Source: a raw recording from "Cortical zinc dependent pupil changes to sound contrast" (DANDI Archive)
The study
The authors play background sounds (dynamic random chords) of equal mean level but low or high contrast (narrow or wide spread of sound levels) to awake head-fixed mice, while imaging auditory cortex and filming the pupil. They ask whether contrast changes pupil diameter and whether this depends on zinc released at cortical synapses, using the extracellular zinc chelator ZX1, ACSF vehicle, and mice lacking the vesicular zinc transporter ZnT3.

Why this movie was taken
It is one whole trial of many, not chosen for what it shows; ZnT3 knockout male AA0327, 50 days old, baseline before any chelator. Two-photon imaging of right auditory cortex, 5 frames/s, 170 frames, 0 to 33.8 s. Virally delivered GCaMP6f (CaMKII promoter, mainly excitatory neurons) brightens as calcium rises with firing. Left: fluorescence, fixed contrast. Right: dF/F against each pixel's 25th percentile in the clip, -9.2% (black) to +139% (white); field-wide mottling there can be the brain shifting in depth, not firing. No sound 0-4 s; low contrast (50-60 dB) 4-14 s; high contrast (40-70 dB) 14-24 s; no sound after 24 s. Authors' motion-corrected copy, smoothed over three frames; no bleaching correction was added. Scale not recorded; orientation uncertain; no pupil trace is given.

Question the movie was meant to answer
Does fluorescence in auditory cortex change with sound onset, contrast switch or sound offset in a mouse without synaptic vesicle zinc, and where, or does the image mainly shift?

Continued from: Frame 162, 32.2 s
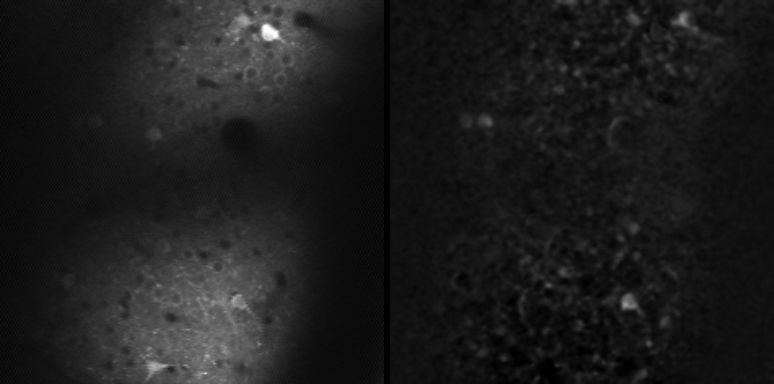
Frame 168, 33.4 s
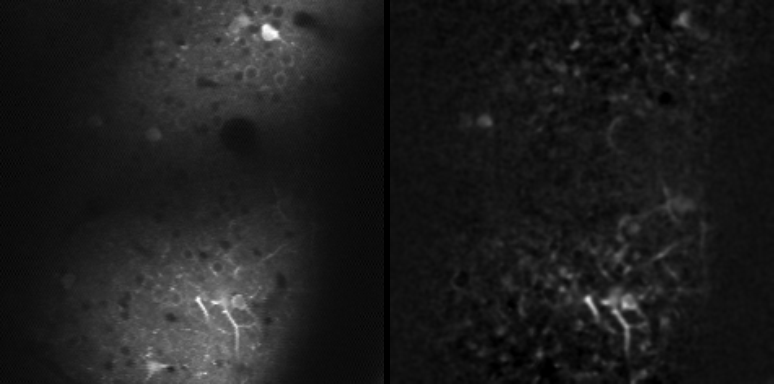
The neurites beside the ring-shaped soma fire again. The rod-like process brightens in place from 32.6 s and peaks near 33.0-33.2 s; the forked dendrite and the blurred hub follow together, rising from 33.0 s to their brightest at 33.4 s. Fork and hub moving as one fits a single neuron filled by back-propagating spikes. The rod's lead of about 0.4 s, seen more briefly near 28.4 s, suggests that it belongs to another cell or is driven first by its own local input. These are the same outlines that lit at 27.0 and 29.0 s, and the surrounding discs and somata hold still, so recurring bursts explain them better than the plane sweeping through successive levels.

Over the same interval a star-shaped process joined to a thin fibre brightens beyond the lower patch, and long fibres light at its margin, so the bout involves more than one arbor. The ring-shaped soma rises only slightly. Of the two somata beyond the void, the more recently raised one fades.

More than nine seconds after offset, this is spontaneous or arousal-linked activity, not a sound response.

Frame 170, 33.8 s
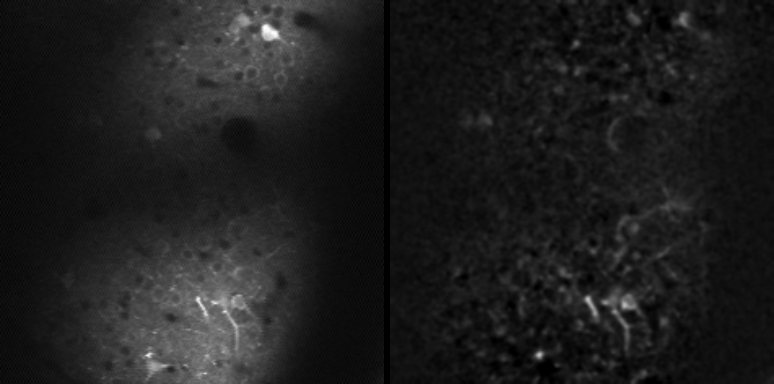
The last burst fades as the trial ends. From 33.4 to 33.8 s the forked dendrite, hub and rod-like process dim together in place and the margin fibres weaken, as calcium clearance would make them do. The brighter soma beyond the void also fades.

A compact spot beside the steadily bright soma near the lower patch's outer edge appears by 33.6 s and brightens by 33.8 s while that soma barely changes. The same spot lit near 27.8 s, so it is probably a process or small cell with calcium events of its own; the recording ends before its decay could tell.

Overall, this trial shows a real depth drift in its first eight to ten seconds, sparse firing in silence before and after the sound, a step in the lower patch's felt at the contrast switch, and several cells firing together at offset. Sound onset gives only one faint candidate cell, during drift. So some apparent sound-linked changes occur without vesicular zinc, but one trial without repeats, a pupil trace or a zinc-intact comparison can neither confirm that they are evoked nor say what zinc would add.

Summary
Excitatory neurons in auditory cortex report spiking as calcium entry through GCaMP6f. Normally, sound drives them through thalamic and cortical inputs, and zinc co-released at many glutamatergic synapses raises principal neurons' gain (PMC5876454); this mouse lacks that vesicular zinc. The cortex shifted in depth at first, fastest in the first second, then drifted until about 8-10 s. In silence, one lower-patch neuron fired strongly from 1.4 s, its dendrites dimming from about 2.2 s, during a diffuse brightening of both patches; an outer-edge soma followed by 3.4 s. Low-contrast sound at 4.0 s recruited no clear shared response. A small upper-patch neuron probably fired in bouts, peaking near 9.8, 12.2, 17.8 and 23.0 s. At the switch to high contrast the lower patch's felt of fine processes brightened in a step and stayed up. At offset, several cells and processes fired together. From 26 s, bouts of dendritic and somatic calcium recurred in settled tissue: a neuron with a hub and forked dendrite at 27.0, 29.0 and 33.4 s, a ring-shaped neuron at 27.4 and 30.2 s, and the upper patch's felt at 31.2 s.

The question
The movie answers this partly. Onset (4.0-4.6 s): no clear patch-wide rise; one faint ring-shaped soma peaks at 4.4 s, but the tissue was still moving. Switch (13.8-14.4 s): fluorescence on one flank of the lower patch rises about 6%, the largest step after 5 s, and lasts through most of the high-contrast sound without matching rearrangement of unlabelled discs; the other flank does not change. Offset (24.0-25.0 s): a ring-shaped soma, an inner-margin wedge, an edge soma with its dendrite and a process beside the upper vessel light within about 0.4 s of one another, with a lift of the lower patch's felt. These are probable responses or arousal changes at those moments. Image shift dominates only at the start; after about 20 s nearly all unlabelled discs keep their places, so the later changes are mainly activity, though shifts of a micrometre or two cannot be excluded. One trial, with no repeats, zinc-intact comparison or pupil trace, cannot test zinc's role or the pupil effect.

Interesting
1. Only one flank of the lower patch brightened at the switch, with few resolved somata. It may be input from frequency-matched axons, or a slight tilt of the tissue. Confidence is good in the step, moderate that it is neural. Average many trials, map tone preference across the patch and add a calcium-independent red label.

2. The small upper-patch neuron averaged about half its late low-contrast signal during most of the high-contrast sound, then recovered before offset. It may follow contrast gain, particular chords or arousal. Confidence is good in the fluctuation, low in its cause. Align many trials to chord identity and pupil size, in both contrast orders.

3. The forked dendrite and hub lit together at 27.0, 29.0 and 33.4 s, with the rod-like process leading by up to 0.4 s. They may be one neuron bursting and a second cell or a locally driven dendrite. Confidence is good that the same outlines recur, moderate that this is firing rather than micrometre-scale movement. Image a small volume quickly and trace the arbors.

